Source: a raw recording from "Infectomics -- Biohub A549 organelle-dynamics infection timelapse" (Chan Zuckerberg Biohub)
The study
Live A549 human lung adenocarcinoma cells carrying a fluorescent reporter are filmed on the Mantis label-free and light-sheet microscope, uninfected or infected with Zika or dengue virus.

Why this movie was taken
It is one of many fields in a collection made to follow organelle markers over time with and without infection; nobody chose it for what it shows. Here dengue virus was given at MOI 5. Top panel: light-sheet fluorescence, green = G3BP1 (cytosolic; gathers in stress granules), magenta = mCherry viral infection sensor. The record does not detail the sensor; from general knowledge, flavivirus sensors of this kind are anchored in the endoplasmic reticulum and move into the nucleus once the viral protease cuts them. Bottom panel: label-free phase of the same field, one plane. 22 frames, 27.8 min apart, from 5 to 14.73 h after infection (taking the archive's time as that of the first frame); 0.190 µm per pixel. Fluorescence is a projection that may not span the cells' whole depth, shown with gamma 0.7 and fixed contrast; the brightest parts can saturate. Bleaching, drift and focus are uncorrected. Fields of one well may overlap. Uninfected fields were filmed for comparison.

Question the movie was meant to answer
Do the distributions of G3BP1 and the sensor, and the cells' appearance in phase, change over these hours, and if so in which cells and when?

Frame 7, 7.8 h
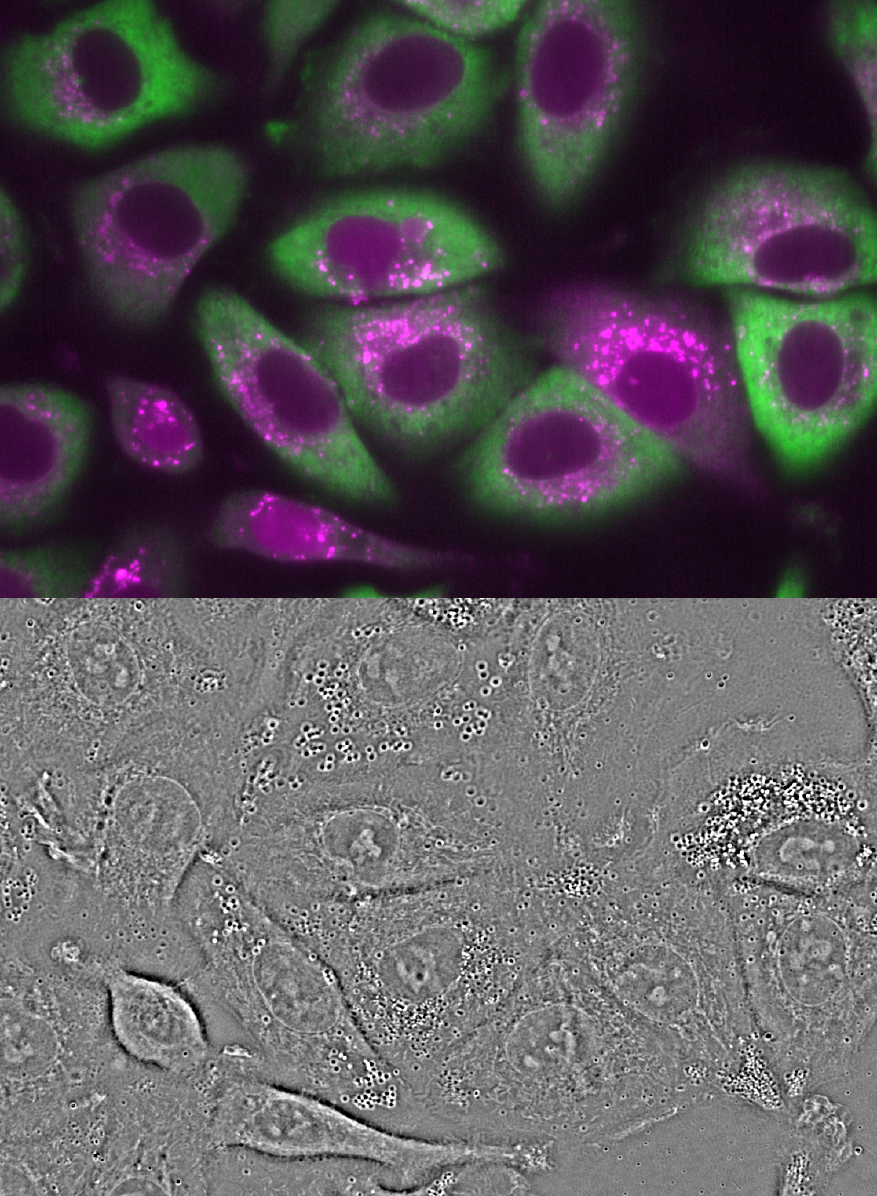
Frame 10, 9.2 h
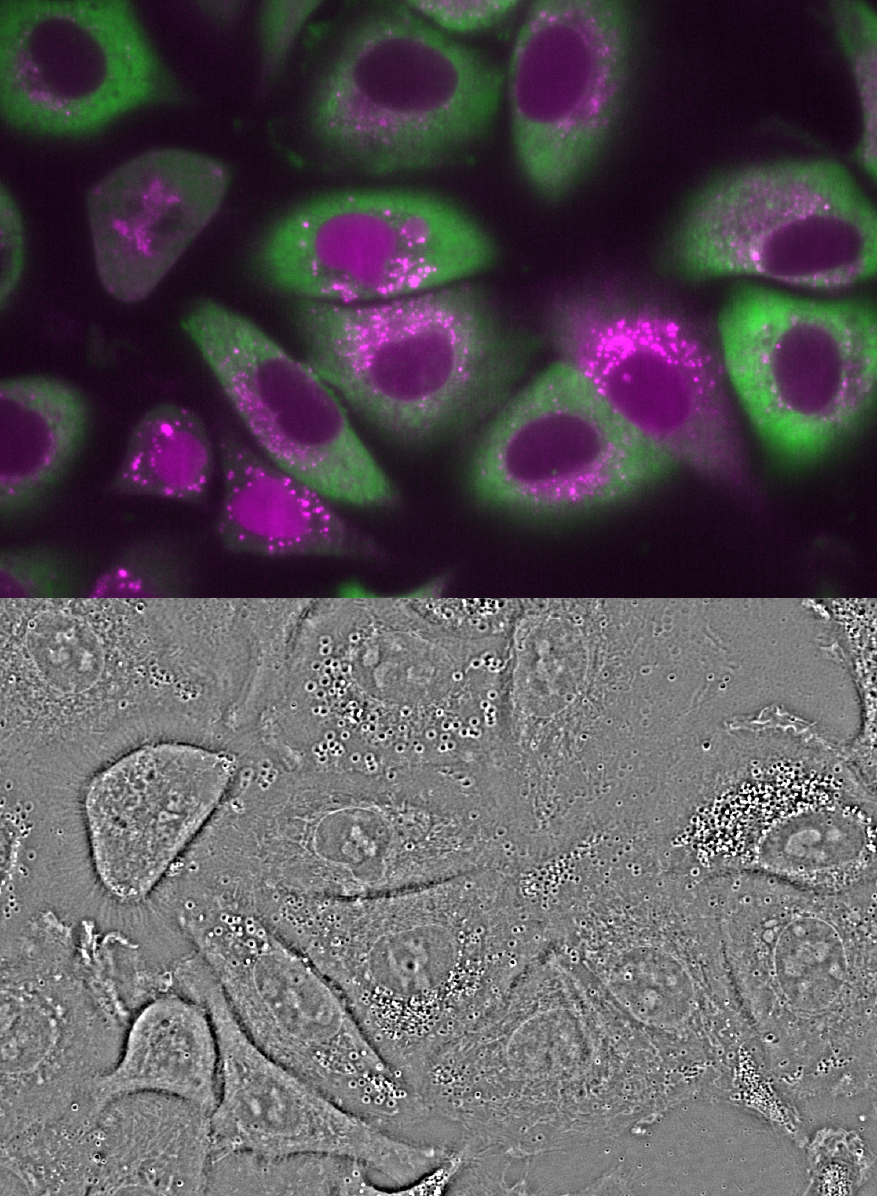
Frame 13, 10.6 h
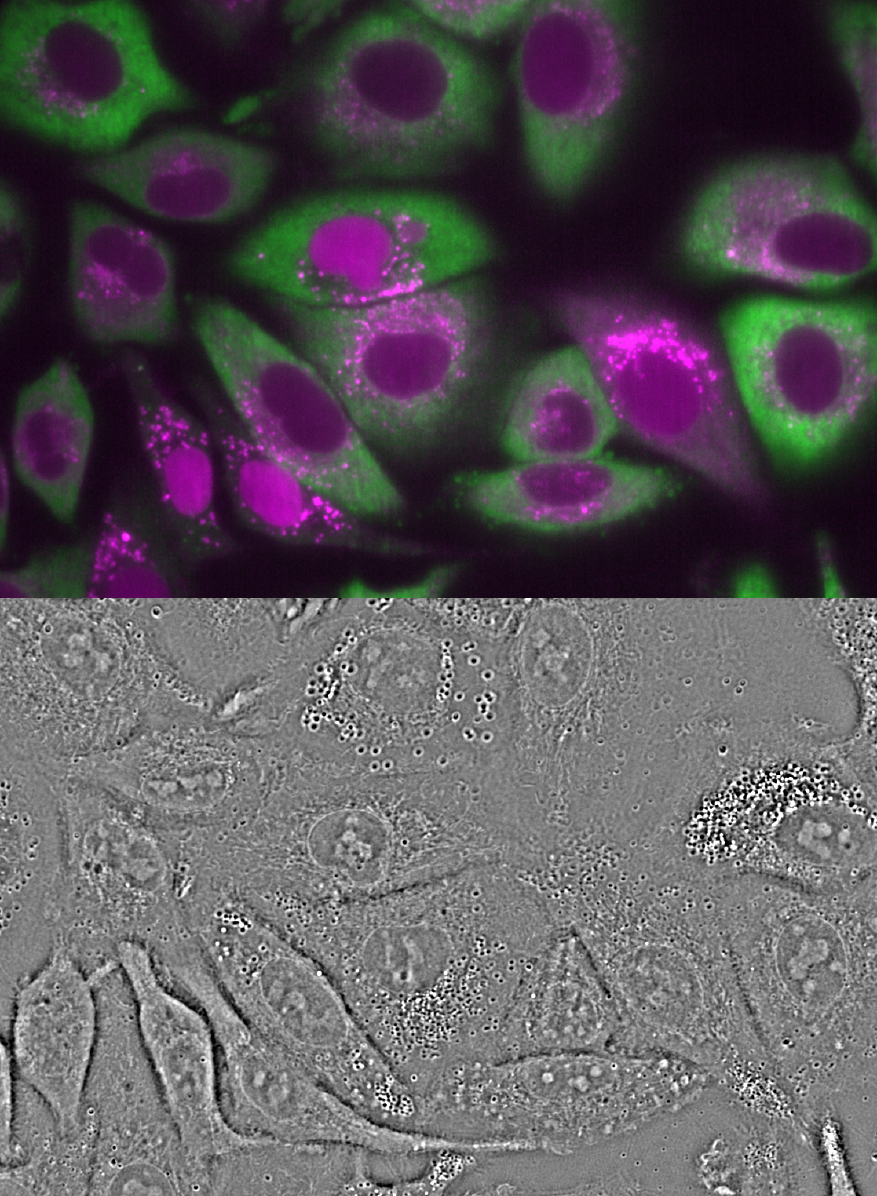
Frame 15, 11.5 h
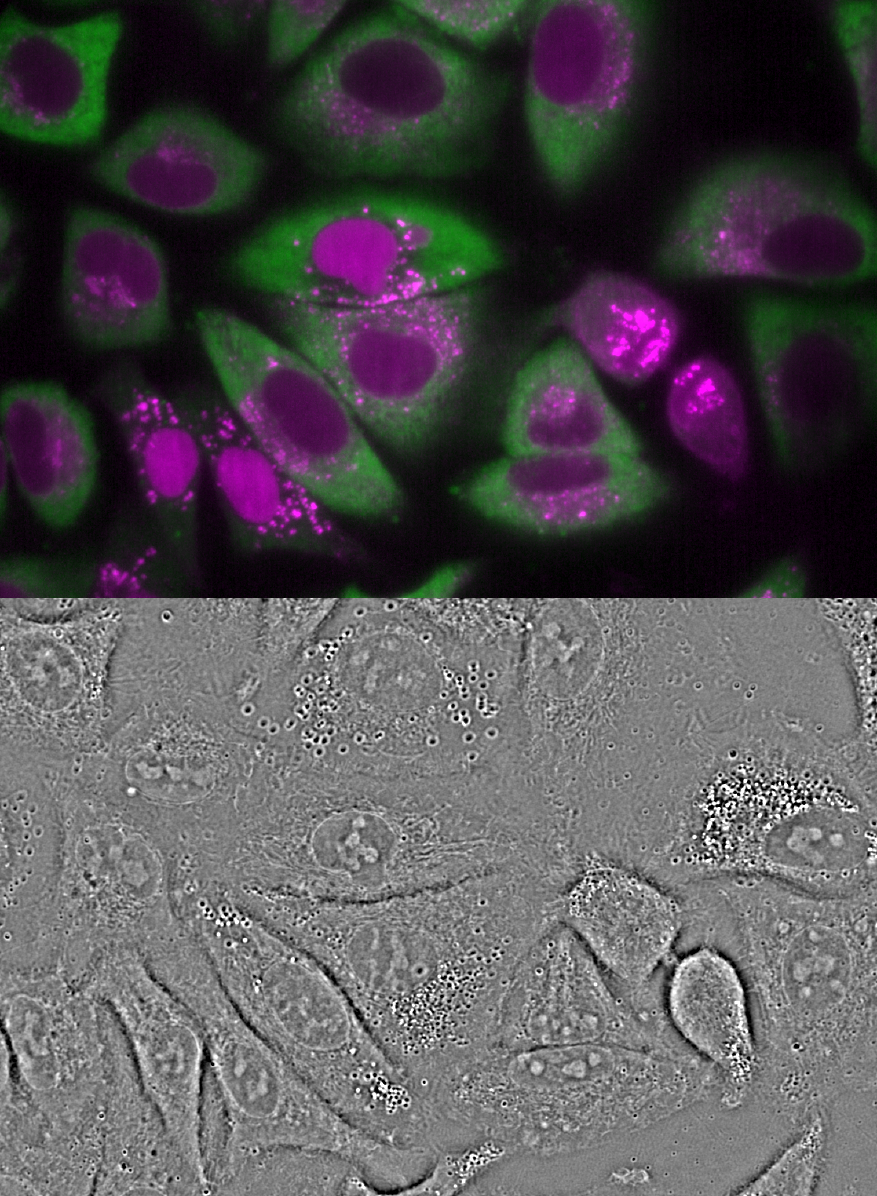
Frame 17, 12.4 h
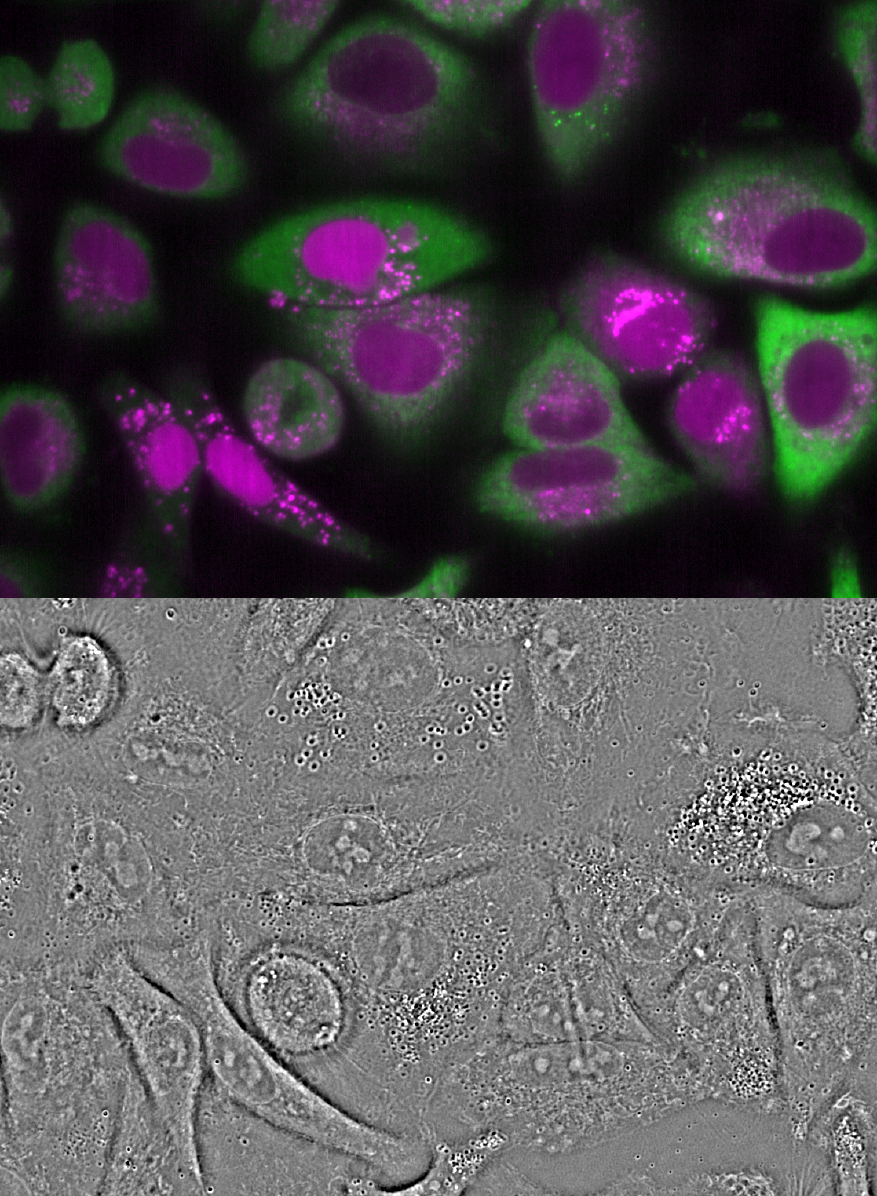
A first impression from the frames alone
Two touching, undivided cells move sensor into their nuclei about four hours apart, one early and one late but steep. The lens-shaped nucleus overtakes its cytoplasm from about 7-8 h. Its neighbour rises slowly from about 10 h and steeply after 12.4 h, reaching a similar level by 14.7 h. Neither divides and both keep ordinary nuclei and nucleoli in phase. From general knowledge, cleavage by NS2B-NS3 would release the sensor for import. The two cells had the same bulk exposure, so the lag needs a cell-intrinsic cause (dose, entry time, replication lag, sensor level). The late, steep rise looks more like a threshold than a gradual leak, but that is inference.

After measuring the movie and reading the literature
Touching dengue-exposed cells switch sensor hours apart
Two touching lung cancer cells in a dengue-treated well move an infection sensor into their nuclei roughly three to four hours apart; no tracked uninfected cell did this, but the cause was not tested and image brightening adds to the second cell's steep rise.

What was not tested comes first. No viral antigen stain, protease-dead sensor or inhibitor accompanies these data, and the sensor design is undocumented. Protease release is inference.

The observation itself is real, in both of the two named cells. A lens-shaped cell and the lipid-rich cell touching it stay undivided, and both accumulate sensor in the nucleus. Nuclear signal passes cytoplasmic signal at 7.3 h in the first and 11.5 h in the second, and ends at 691 and 763 units. After brightness correction the lag is 3.7-4.3 h at most levels, but only 2.7 h at the first 25% rise.

By one criterion, 17 of 45 tracks in three fields of the infected well respond, against 0 of 26 in three uninfected fields. Each side is a single well. In the lens cell, whole-cell sensor stays nearly constant to 12.9 h while nuclear content rises several-fold, so sensor is redistributed. G3BP1 stays out of both nuclei, which argues against a leaky envelope.

Several measurements count against "late but steep". Of ten late responders, nine have maximum slopes of 33-89 per hour; only the lipid-rich cell reaches 216. All three uninfected fields brighten over the last frames, and all 17 responders have their steepest slope then, whatever their onset. Dividing out the field brightening gives 155 per hour, still about 1.7 times the lens cell's, though control nuclei brighten less than whole fields, so this may over-correct. The lipid-rich cell's total sensor also rises late by more than the drift, so its steep phase is not shown to be simple transfer. A break near 12.5 h fits better than an exponential, but in one cell. A threshold is not supported. The projection may not span the cells' depth and could affect absolute levels; it is unlikely to reverse the nuclear-to-cytoplasmic ratio with G3BP1 exclusion unchanged.

The best explanation is dengue protease release with ordinary variation in the start and speed of infection. The second cell was already rising slowly near 7.7 h, so slower growth may matter as much as later entry. Neighbour-to-neighbour spread is unlikely: particle release in A549 is reported from about 16 h.

There is no source paper. The nearest opened work, FlavER, reports dengue-driven nuclear reporter from about 8 h, half-maximum near 14 h fitted in 23 single cells, with flat mock cells. Single-cell variability in viral timing is established. What remains new is one measured touching pair. The result is ordinary.

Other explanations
1. Brightness, focus or projection drift makes the late rise. For: 3 of 3 uninfected fields brighten; all 17 responders peak in slope at 12.4-13.8 h; the lipid-rich cell's total also rises. Against: correction leaves a 3.4-fold nuclear rise (181 to 617), and N/C, which cancels gain, reaches 3.5. Contributes to steepness; about 3% as the whole event.
2. Similar onset, different growth rate. For: first breakpoints 6.8 h (lens) and 7.7 h (lipid); nuclear excess grows about 0.87/h vs 0.38/h over the same range (5 and 9 points). Against: small background-sensitive early slope, two cells. About 35%; a form of variable kinetics.
3. More sensor, or late new sensor, in the lipid-rich cell. For: initial whole-cell sensor 5.2 vs 4.3 million, and a late rise to 7.1 million. Against: cannot by itself raise N/C or delay onset. Likely partial contributor to steepness.
4. Spread from the lens cell to its neighbour. For: contact and order. Against: published particle release in A549 begins about 16 h. About 3%.
5. Leaky nucleus, cell cycle or non-viral proteolysis. Against: G3BP1 excluded, no division, 0 of 26 controls. About 6%; non-viral proteolysis in infected cells is not excluded directly.

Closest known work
Nearest, opened: PMC9640912 (FlavER). ER-anchored, NLS-tagged reporter cut by dengue protease, live U2OS cells at MOI 10; nuclear reporter begins about 8 h; half-maximum time fitted for each of 23 infected cells, averaging about 14 h; 12 mock cells flat. Same kind of readout, onset window and single-cell timing; captions of Figure 7C-D suggest the behaviour is plotted (figure not viewed). Differs: other cell line, rise described as linear, no comparison of touching neighbours in the text read. Left as new: only one touching A549 pair with a measured lag, and an unproven break in one cell.
PMC4697809 (opened): dengue reporter virus in single A549 cells, variable onset; low MOI, much later detection.
PMC8100109 (opened): poliovirus single-cell midpoint, slope and lag distributions.
PMC8402812 (opened): review of cell-to-cell variability, including dengue and Zika.
PMC5826272 (not opened, abstract only): extreme heterogeneity of dengue and Zika RNA between cells.
PMC5697845 (not opened): protease-released nuclear dengue sensor in BHK-21 cells.

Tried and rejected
Saturation: none in either nucleus. Background step near frames 13-14: seen in all fields opened, removed per frame; nuclear N does not jump there. Display gamma: reversed before measuring. Projection: it may miss part of the cell depth and could alter absolute intensity, including the lipid-rich cell's late total; it is unlikely to create the N/C reversal while G3BP1 exclusion is unchanged. Whole-cell masks leak into neighbours in some frames (lipid-rich cell, frames 6, 9, 17), so totals are rough. Sisters: two daughters of a division near 5.9 h, sampled by hand, read 263 and 356 at 7.8 h, 513 and 537 at 11.9 h, 617 and 794 at 14.7 h; two daughters of a division near 9.6 h cross 1.5x at 13.3 and 12.4 h. Two pairs, not perfectly alike, so no claim. Infected-well tracks below the criterion also drift up in nuclear signal after frame 12 (1.27x, 1.46x and 2.04x, n 8, 17, 1, against 0.99-1.16x in controls), so the cut-off is arbitrary. Automatic tracks miss edge and dividing cells; counts are not prevalence.

